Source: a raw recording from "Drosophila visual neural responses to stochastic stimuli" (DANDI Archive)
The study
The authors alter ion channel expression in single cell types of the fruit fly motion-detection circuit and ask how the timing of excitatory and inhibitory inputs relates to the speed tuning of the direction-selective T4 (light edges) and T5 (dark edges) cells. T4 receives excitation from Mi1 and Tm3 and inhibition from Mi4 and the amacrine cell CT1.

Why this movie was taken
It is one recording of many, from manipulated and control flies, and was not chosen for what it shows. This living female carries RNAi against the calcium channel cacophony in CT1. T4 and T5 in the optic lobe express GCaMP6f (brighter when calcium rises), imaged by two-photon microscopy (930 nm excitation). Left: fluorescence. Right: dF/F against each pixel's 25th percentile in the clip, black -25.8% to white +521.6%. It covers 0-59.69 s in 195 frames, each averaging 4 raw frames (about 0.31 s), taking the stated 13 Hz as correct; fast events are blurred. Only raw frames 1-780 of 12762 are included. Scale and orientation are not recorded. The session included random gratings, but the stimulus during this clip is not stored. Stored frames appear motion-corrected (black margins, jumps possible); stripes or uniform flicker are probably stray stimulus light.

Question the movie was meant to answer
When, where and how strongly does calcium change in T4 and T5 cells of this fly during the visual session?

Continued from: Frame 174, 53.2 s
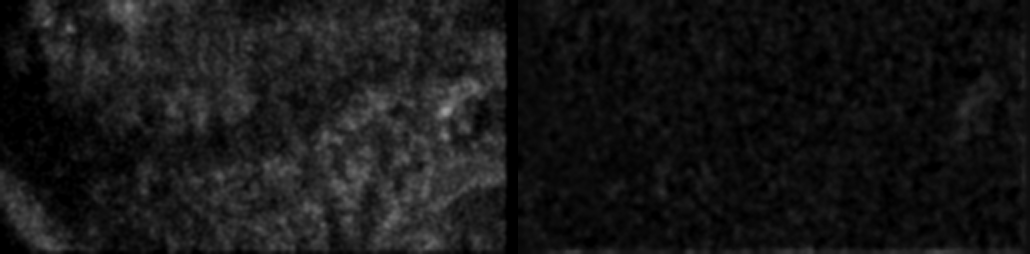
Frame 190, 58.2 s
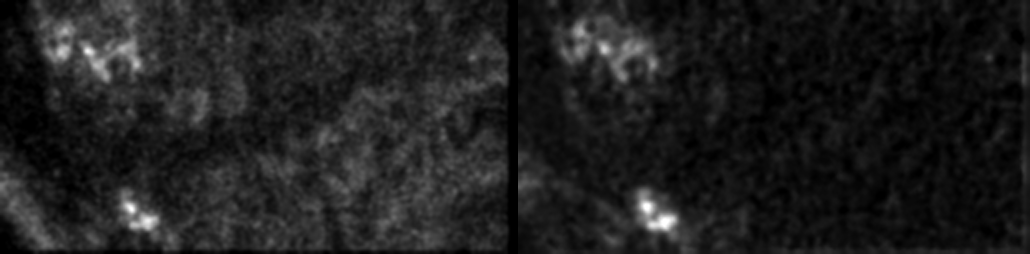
The T4/T5 population rests for about three seconds, then two separate groups respond strongly while the far side stays silent. The small far-side rise of 52.6-53.2 s is gone by 53.5 s, except for a faint spot at 54.2 s, and its decay within about a second is what GCaMP6f would show after a brief, weak drive.

A small spot near the lower border is weakly active at 55.7 s and quiet at 56.6 s. Just inward of it, a compact cluster gains calcium from 56.9 s and reaches the top of the display by 58.2 s. The upper group, near the outer edge, follows about half a second later, going from rest at 57.2 s to strong activity by 58.2 s across many beaded profiles that may be terminals. Neurites inward of it and the diagonal band show only a slight rise.

New motion is probably depolarizing cells in limited parts of the map. The near-paired onset recalls the two-group response at 9.5 s, and the upper group lights up in closely the same pattern, so largely the same neurites have returned. Strong responses after the weak spell argue against lasting fatigue or indicator loss.

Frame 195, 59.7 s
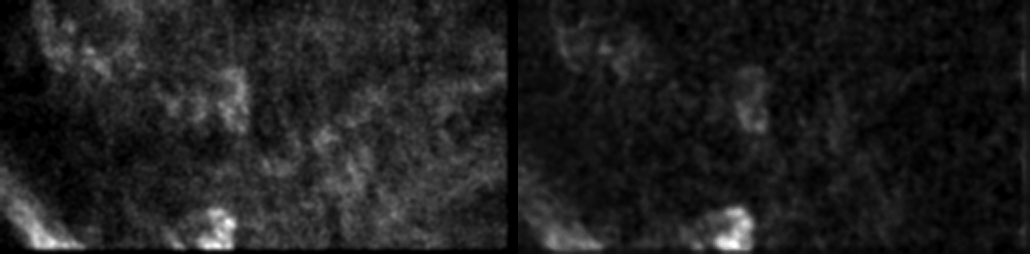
Calcium activity is passing inward through both T4/T5 groups, so the new response now shows the order of a sweep. Near the lower border, the compact cluster loses GCaMP6f signal after 58.5 s and has lost most of it by 59.4 s. Its far-side neighbours, faint at 58.8 s, strengthen steadily and are strongly active by 59.7 s. Both sets are visible together at 59.1 s, so this is a handover between neurites rather than tissue drift.

The upper beaded profiles decline gradually, probably as drive ends and calcium is cleared, while a separate cluster inward of them rises moderately from 59.4 s. The neurites between them show little extra calcium, so they may be poorly driven or tuned differently.

The diagonal band, only slightly raised before, climbs steeply at 58.8 s, peaks at 59.1-59.4 s and is easing by 59.7 s, close in time to the lower group's handover. This closely repeats the sequence at 9.5-10.8 s, in the same direction and largely the same neurites, suggesting similar motion returned. The clip ends before the new clusters visibly peak, and CT1's contribution remains untested.

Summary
T4 and T5 cells compare excitation and inhibition from neighbouring points in visual space. In other work, preferred motion depolarizes them and calcium enters, which GCaMP6f reports. In this fly, responses came as local episodes separated by near-silence. After a brief response peaking at 0.3 s, the population rested until about 8.6 s. Two groups of neurites then activated, and a second wave passed inward from neurite to neighbour, reaching the narrow cluster by 12.9 s. A far-edge group responded from 13.2 s and recovered from the outside inward by about 18.5 s. Smaller responses followed, with a strong local one near the outer edge at 24-26 s. From 32.9 s strong activity resumed, first on the far side, then in the central group, sweeping outward to the edge strip at 36.0-37.8 s. After weak, scattered activity, a second outward sweep crossed the map at 46.8-48.3 s. Strong activity returned at 57-59.7 s and handed over inward much as at 9.5-10.8 s. These sequences fit motion crossing a retinotopic map, probably with drive ending between episodes.

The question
The movie answers this partly. It shows when and where within the field calcium rises: in central and lower groups at 12.3 s, in separate oblique and lower-border neurites at 19.1 s, in the edge strip and narrow cluster at 36.0 s, near the outer edge at 48.0 s, and in the lower group with weaker upper clusters at 59.7 s. Strong responses reach the display limit, about fivefold above baseline; peaks beyond it are clipped, and the clip-derived baseline hides any steady elevation. Most neuropil is quiet at any moment. Five other flies, three of them genetic controls, are also most active near 12, 25, 34, 47 and 58 s, so a shared stimulus schedule probably sets these episodes, rather than the knockdown. T4 cannot be separated from T5, nor subtypes or layers identified. Without the stimulus record, tuning is unknown. With few flies and different imaging planes, CT1's effect remains untested.

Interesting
1. Activity moves inward at 11.1-12.9 s but outward at 34.8-36.3 s and 46.8-48.3 s, and largely the same edge strip takes part at 11.1 s and 36.0 s. Intermingled subtypes with opposite preferences may respond in turn. The sequences are clear; their cause is uncertain. Present single edges in known directions while labelling one T4 or T5 subtype.

2. Far-edge neurites stayed above half their peak for about 2 s at 13.2-18.5 s (up to 4 s in the innermost), against 0.6 s in the wave before. The same neurites needed only about 0.6 s at 33 s, so longer drive is likelier than slow clearance. Responses lasting over 2 s also occur in one control fly, so weakened CT1 inhibition is not required. I am fairly sure of the durations, not of the cause. Compare control and knockdown flies using brief and sustained motion, with voltage imaging.

3. The diagonal band rises largely as a whole and follows the lower-border group (peaks at 10.5, 36-37 and 59.1 s), yet stays at rest when central neurites alone sweep at 47-48 s. It could be an axon bundle or layer pooling cells of that part of the map. Its threefold rises, with quiet neuropil unchanged, make a focus effect unlikely. Confidence is moderate. Image volumes with a calcium-insensitive red marker and trace single cells.

